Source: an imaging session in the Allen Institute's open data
# In a running mouse, VIP interneuron activity differs threefold between familiar pictures across three visual areas

Fourteen minutes before the end of its task, the mouse in this session settled into a steady run and largely ignored the water spout. VIP interneurons in visual cortex are known to follow running and arousal, so they might have settled at a steady high level too. Instead they swung up and down about threefold, together, in three visual areas, in episodes of about ten seconds. The swings followed which of eight familiar pictures was flashing on the screen.

The cells were not being switched on by the pictures. Their firing fell during the flashes and returned in the grey gaps between them. What differed from picture to picture was how deep the pause was and how soon it ended. Recovery from this pause may also account for part of these cells' well-known response to a missing stimulus.

## The circuit and the experiment

Interneurons that express vasoactive intestinal peptide (VIP) mainly inhibit other inhibitory cells, especially those that express somatostatin (SST). Active VIP cells therefore tend to release pyramidal neurons from inhibition (Pfeffer et al., 2013). SST cells inhibit VIP cells in return. Running recruits VIP cells (Fu et al., 2014). High-contrast gratings suppress them and drive SST cells, whereas certain faint gratings excite them (Millman et al., 2020). In the task used here, familiar pictures suppress VIP cells, novel pictures drive them, and their activity ramps up when an expected picture fails to appear (Garrett et al., 2020).

This Allen Institute recording comes from one six-month-old female mouse whose VIP cells carried the calcium indicator GCaMP6f. It follows 71 cells at about 11 frames per second: 30 in primary visual cortex (V1), 21 in the lateral area (LM) and 20 in the anterolateral area (AL). Each area was imaged at two depths, between 151 and 275 µm, roughly layer 2/3. Activity is given as the percentage by which fluorescence exceeded each cell's quiet floor (ΔF/F), averaged over cells; ratios depend somewhat on that floor. "Firing" is inferred from fast rises in fluorescence and is only approximate.

A picture flashed for 0.25 s every 0.75 s, repeating for a block of flashes until another replaced it. Licking after a change earned water. Occasionally a flash was omitted, 174 times in all. The mouse had seen these pictures in 23 earlier sessions but had met omissions in only one. Five minutes of grey screen preceded and followed the hour of task, and ten showings of a 30-second film ended the session.

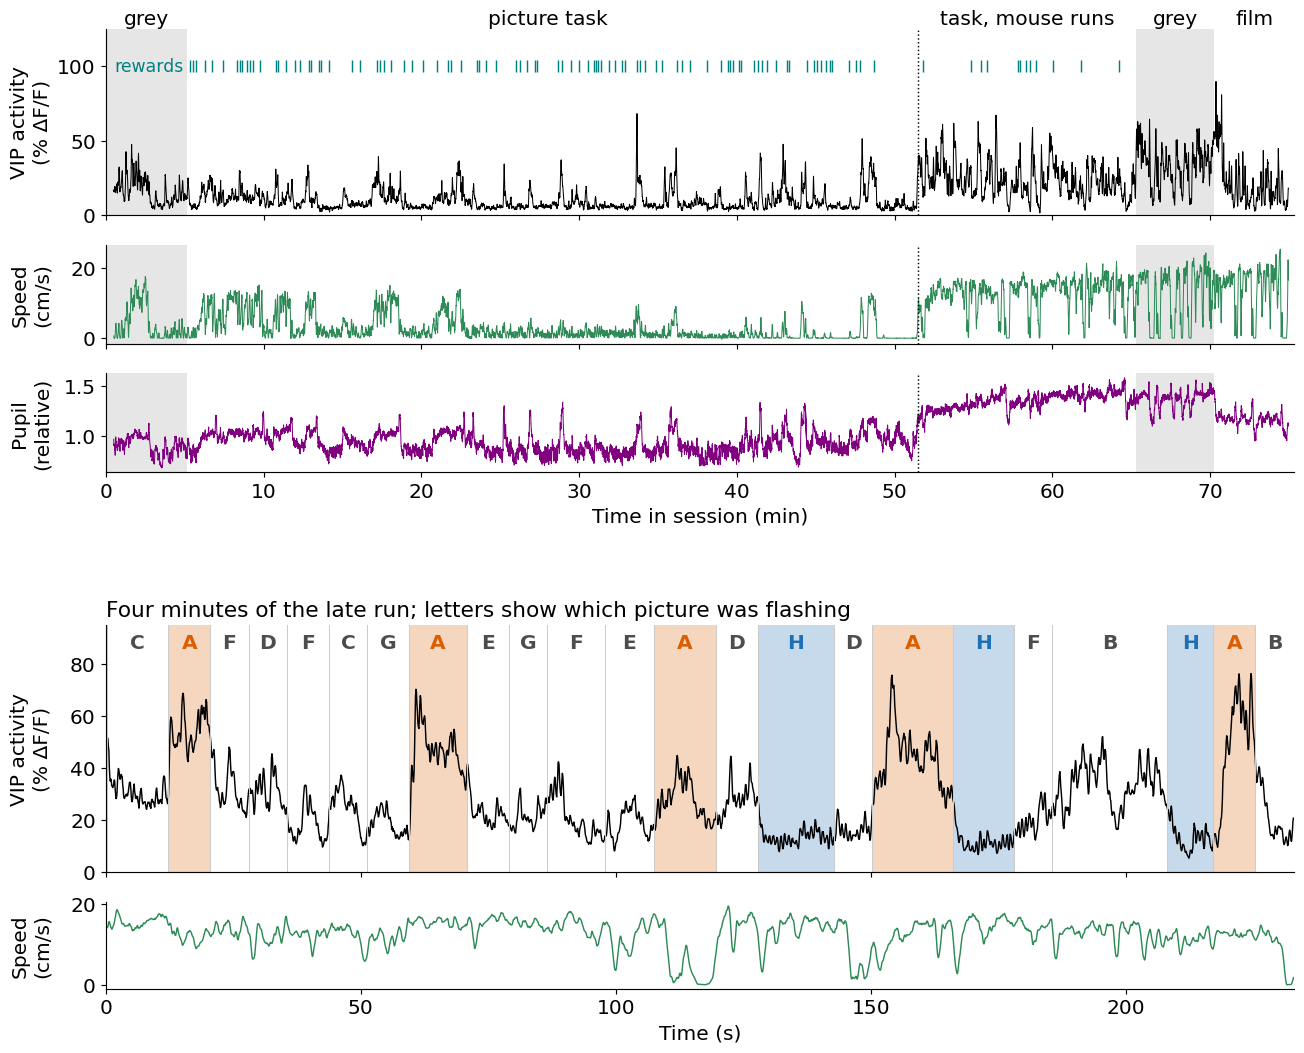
The upper traces show the session's natural experiment. In the first 35 minutes of the task the mouse caught 66 of 74 changes, although it licked freely and also responded to 4 of 10 sham changes. It ran 23% of that time. Performance then declined. In the last 14 minutes, called the late run here, it caught 12 of 76 changes and ran 87% of the time, with a pupil 46% wider. The lower traces show part of the late run. The pictures are lettered A to H, from the highest VIP activity in that period to the lowest.

## 1. The picture sets a level that all three areas share

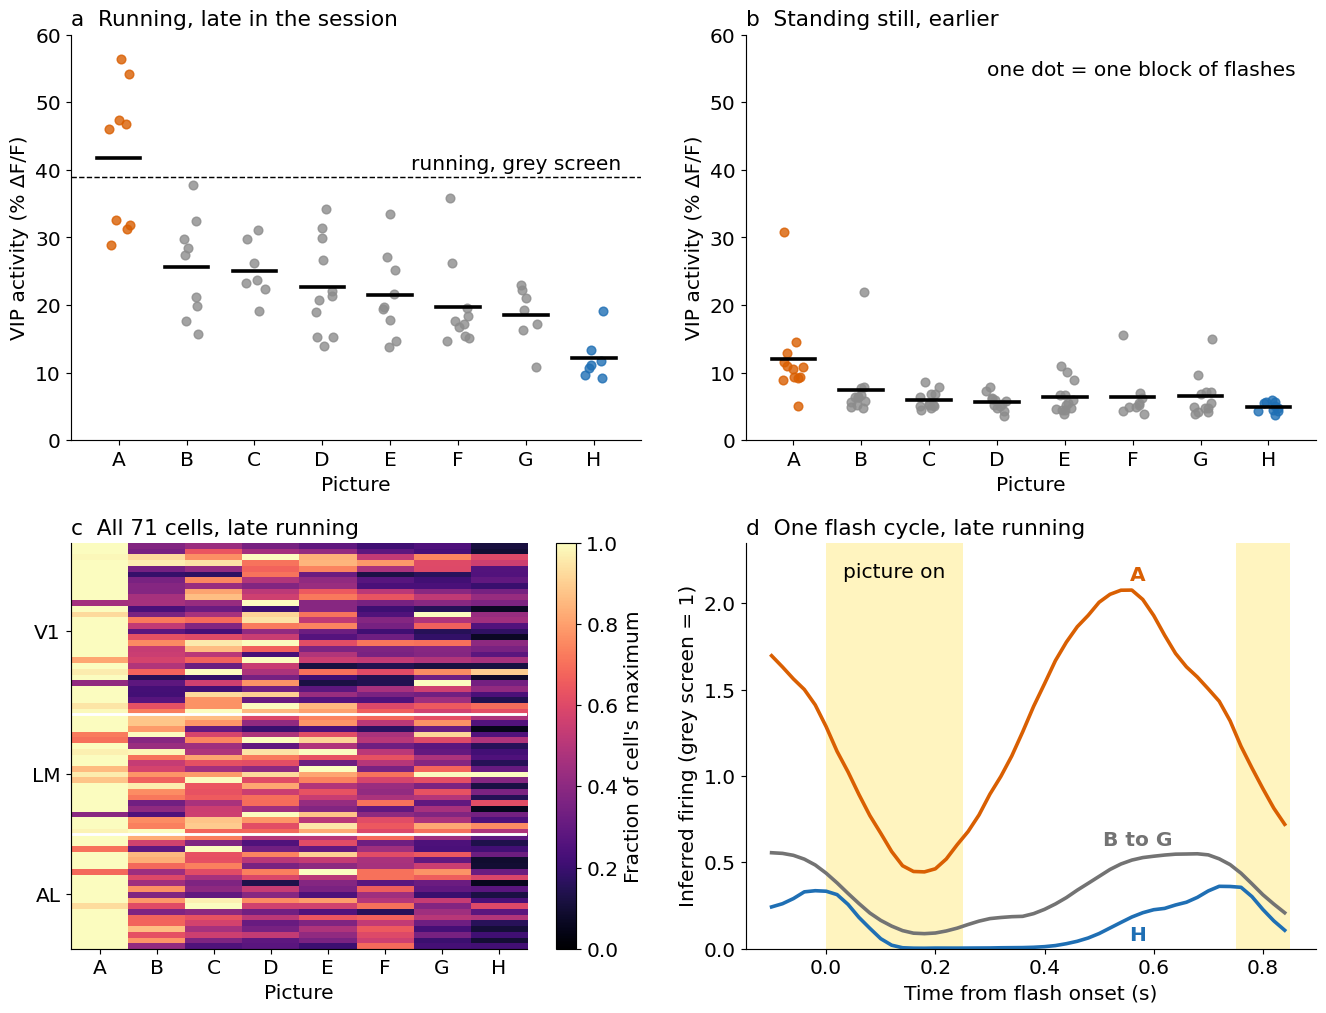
During the late run the population averaged 42% ΔF/F in blocks of picture A, about its level on a grey screen, and 12% in blocks of picture H (panel a). The other six pictures gave 19 to 26%, roughly half of A, and could not be told apart by level. The weakest of nine A blocks exceeded the strongest of seven H blocks. Picture identity accounted for 61% of the variation among 69 blocks, against 10% with shuffled labels (p < 0.001). The first and second halves of the run gave the same profile across pictures (r = 0.96).

The cells largely agreed with one another (panel c). Picture A was the best of the eight for 51 of the 71 cells, H was the worst for 47, and 70 cells were more active with A than with H. The ratio of A to H was 3.1 in V1, 3.2 in LM and 4.6 in AL, and A came first in all six imaging planes.

Behaviour did not explain this. The mouse ran at 13.7 cm/s during A and 14.3 cm/s during H, and its pupil differed by 2%. Picture identity predicted half of the variation in held-out blocks, while speed and pupil predicted none within this steady run. Allowing also for gaze, brain movement and elapsed time left A at 42% and H at 11%. The difference was about eleven times larger in the cell bodies than in the surrounding tissue.

The preference was already present earlier, when the mouse stood still (panel b). Picture A then gave 12%, H gave 5%, and 56 cells favoured A. Early bouts of running did not reproduce the threefold range. Their two usable blocks of A averaged 25%, but H was ordinary at 18%, and an effect of picture emerged only after allowing for behaviour and time (p = 0.01, against 0.8 without).

Beneath the shared level, individual cells had preferences of their own. With the overall level removed, the pattern across cells identified the picture in 74% of held-out late blocks, where chance is 12.5%. The same patterns identified 72% of the early running blocks, so they survived the mouse's loss of interest in the task.

A plausible cause of the shared level is that VIP cells read a broad property of the scene, such as its contrast, through SST cells that pool activity over a wide region. Picture A would then be a poor driver of SST cells and H a strong one. This is a guess, since SST cells were not recorded and the pictures themselves were not available for inspection.

## 2. Pictures differ in how long they keep the cells quiet

While the mouse ran, a flash cut population firing by about 70%, with the minimum roughly 0.2 s after onset. Across all pictures, 43 cells dipped significantly after a flash and none rose. Only two cells rose significantly for an individual picture. Even the favoured picture A lowered firing while it was on the screen (panel d).

After A, however, the cells came back quickly. Their fluorescence had made half of its recovery 0.15 s after the picture vanished, give or take 0.02 s. After H this took 0.39 s, and firing had been all but absent until about 0.15 s into the gap. The other pictures needed 0.29 to 0.39 s. Across the eight, earlier recovery went with a higher overall level (rank correlation −0.82). In the early running bouts, A was again fast and H slow. Because the gap lasts only half a second, a quarter-second delay removes much of the cells' opportunity to fire.

This bears on what the ramp between flashes means. A signal that anticipates the next picture should peak when that picture is due, and the schedule was identical for all eight. After H, firing did peak just before the next flash. After A it peaked about 0.2 s early and had fallen by roughly a third when the flash arrived. The timing depended on the picture that had just gone.

Inhibition that outlasts the stimulus would produce this. It may not be the whole story, because firing in the gaps after A peaked at twice its rate on a steady grey screen. A rebound from inhibition, or excitation triggered by the picture's disappearance, may add to it.

## 3. Firing follows a new picture within about one flash

When A replaced another picture during the late run, fluorescence rose from 19% to 28, 34, 39 and 44% over the first four flashes. When H arrived, it fell from 29% to 23, 17, 13 and 11%. These sequences rest on eight and six changes.

Most of that lag belongs to the calcium signal, which decayed with a time constant of about 0.8 s. Across 69 late changes, inferred firing made roughly 70% of its shift within the first flash cycle, and the previous picture no longer had a detectable influence on it. The level therefore seems to be set largely afresh by each flash, and it does not fade over the first several repeats.

The change itself added little. For 39 changes that the running mouse let pass without licking, activity after the first flash was no different from that after later repeats (25% against about 26%). Omissions left no lasting trace either: firing in the next ordinary gap was back to normal.

## 4. An omission lifts the cells to their grey-screen level or beyond

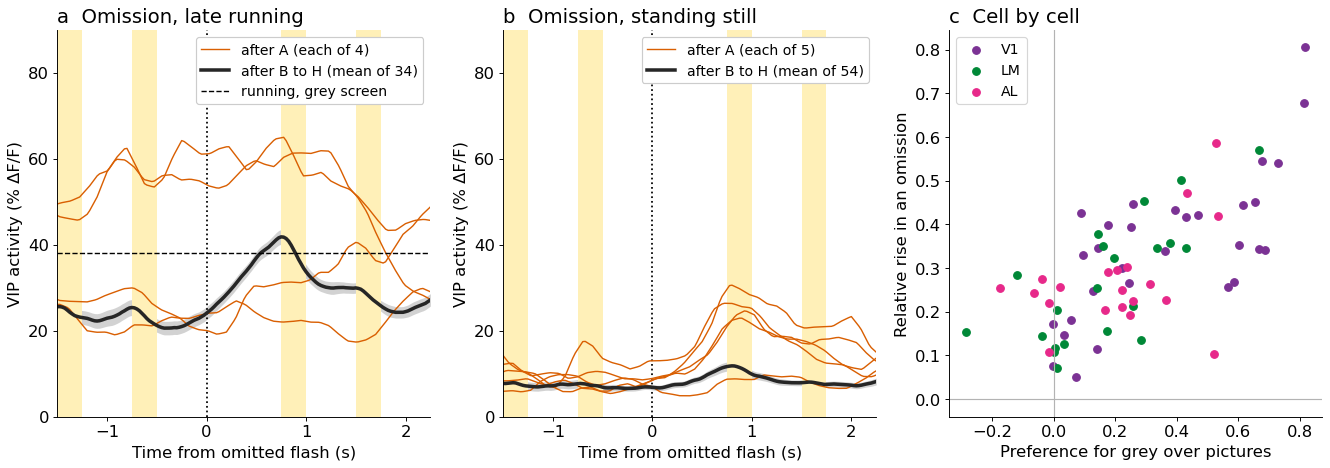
An omitted flash stretches the gap from 0.5 to 1.25 s. Of the 71 cells, 69 increased their activity significantly during it, and none decreased. That is the standard result.

During the late run, omissions after pictures B to H carried the population from 24% to 41% (panel a; yellow bands mark flashes). Minutes later, running in front of a plain grey screen with no flash to expect, the same cells averaged 39%. Omitting picture A added only 4 points, against 17 for the other pictures (p = 0.003). That comparison is provisional: only four such omissions occurred, two starting well above the grey level and two well below it.

The more a cell preferred steady grey to the stream of pictures, the larger its relative rise during an omission (panel c; rank correlation 0.67). This held within V1 and LM but was not significant in AL. It also held when the preference was measured at the start of the session and the omissions nearly an hour later (0.58).

One reading is that part of the omission response is the recovery that the next picture normally interrupts. Electrical recordings in this task likewise found that visual cortical firing ramps smoothly through the moment of omission (Science Advances, 2025). Across all omissions, the added activity said little about which picture was missing (14% correct), in line with an earlier report (iScience, 2025), although some picture information remained during running.

Recovery alone does not fit, however. The cells were still climbing when the next flash arrived, so the match with grey may be a coincidence of timing. In early running, omissions reached 31%, above the 25% of the opening grey screen. Cells with no preference for grey also rose. Firing late in an omission was 2.2 times its steady grey-screen rate, although inferred firing tends to undercount sustained activity. A rebound or a contribution from expectation may supply the excess.

## 5. The omission response grows with running, with or without interest in the task

Omissions raised activity by 5 points when the mouse stood still, by 13 during its early bouts of running and by 16 during the late run (59, 27 and 38 omissions). Still and running differed clearly (p < 0.001). The two running periods did not (p = 0.28), although the mouse was working for water through most of the first and had nearly stopped in the second. In all three states activity rose about 1.7-fold, so the response scaled with the ongoing level. The rise also came earlier during running. It reached half height 0.34 s after the missing flash was due, compared with 0.54 s at rest.

There was no sign of a startle. The pupil widened by only about 1% during an omission, and neither this nor any change in speed tracked the size of the neural response.

At rest, the effect of picture A appeared to reverse (panel b). Omissions after A now produced the larger rise, 12 points against 4 (five omissions in three blocks, p = 0.02). One mechanism could give both results. Running would supply a steady excitatory drive, perhaps cholinergic, and the cells would fire once the picture's inhibition had decayed below that drive. With strong drive and picture A, they escape in every ordinary gap and an omission has little to add. With weak drive they need the longer gap, and they escape most readily after A. This is a hypothesis built on few trials, and running cannot be separated here from the arousal that accompanies it.

The cells showed no clear link to success. Within each phase of the session, activity before a caught change did not differ from activity before a missed one (p > 0.1). No cell fired significantly more after reward, although reward responses are known in VIP cells (eLife, 2022). That negative result is weak, because licking moved the brain: the three shallow planes dimmed and the three deeper ones brightened as licking began.

## 6. Without a stimulus, the cells are active and coordinated

On the final grey screen the population averaged 39% while the mouse ran and 15% while it paused. Fifty cells followed speed significantly.

The picture stream removed much of this running-related activity. Pictures B to H held the running population at 21%, a little over half of its grey-screen level, even at matched speeds. All 30 V1 cells were more active on grey, as were 17 of 21 in LM and 15 of 20 in AL. Slow drift is an unlikely cause, since the grey period before the task also exceeded the early task during running (25% against 15%).

On the final grey screen, pairs of cells in the same plane fluctuated with a correlation of 0.26, and pairs in different areas with 0.21. With speed and pupil accounted for, these fell to 0.16 and 0.09, against zero for time-shifted traces. Pairs that fluctuated together on grey also did so during the task, beyond their shared dependence on pictures and behaviour (similarity 0.46, against 0.10 with cells shuffled within planes). The population therefore seems to receive both a widespread input and more selective inputs that persist whether or not there is anything to see. Their sources cannot be identified from this recording.

## 7. A film separates V1 from the higher areas

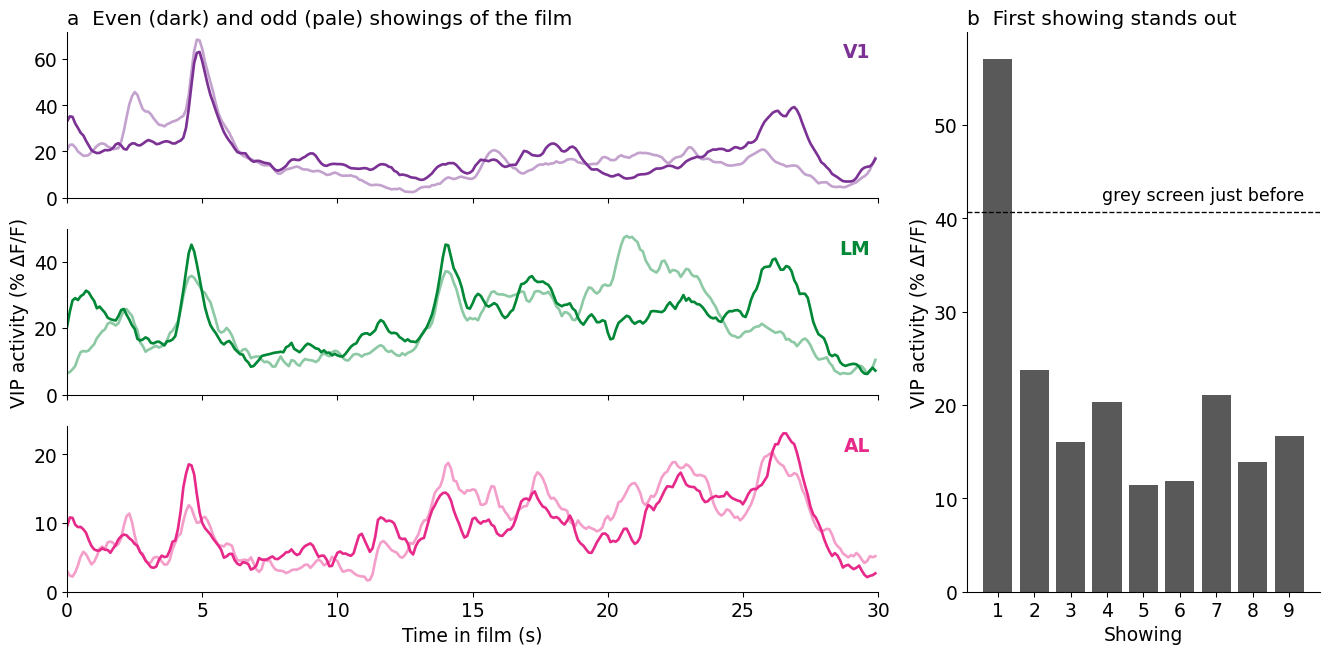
Cells that flashed pictures mostly suppressed nevertheless followed a film. Across the second to ninth showings, 66 of 71 cells repeated their time course more than chance allows, and 65 did so with speed and pupil accounted for. The median correlation between single showings was modest, 0.22. About 4.9 s into the film, the V1 population surged to 66%, from a film average of 18%.

Apart from a shared peak near that moment, the areas, so alike in their ranking of pictures, now diverged (panel a). LM and AL followed nearly the same time course (r = 0.82), while V1 resembled neither closely (0.28 and 0.17). The imaged patches may simply view different parts of the screen, or the higher areas may weigh motion differently. Either way, a single global arousal signal cannot explain these responses.

The first showing was exceptional (panel b). Activity averaged 57%, above the preceding grey screen, then dropped to 24% on the second showing and 16% over the next seven. The tenth, not plotted, contained an unexplained surge and averaged 31%. Sixty-eight cells declined from the first showing to the second, even though the mouse ran faster during the second. This resembles the known response of VIP cells to novelty, but the mouse had probably seen the film in an earlier session. It is a single event, and the abrupt change of context could equally explain it.

## What this suggests about the circuit

In this mouse, how active the VIP cells could be went with running and arousal, and the picture just seen determined how much of that activity appeared, and when. Averaging over pictures would have hidden a threefold range in the late run, as large as the effect of running on a grey screen. If these cells disinhibit pyramidal neurons as they do in other experiments, then each scene helps set the state of inhibition that the next scene meets, across several visual areas at once. Whether other mice single out the same pictures, and whether SST cells show the opposite ranking, are the natural tests.

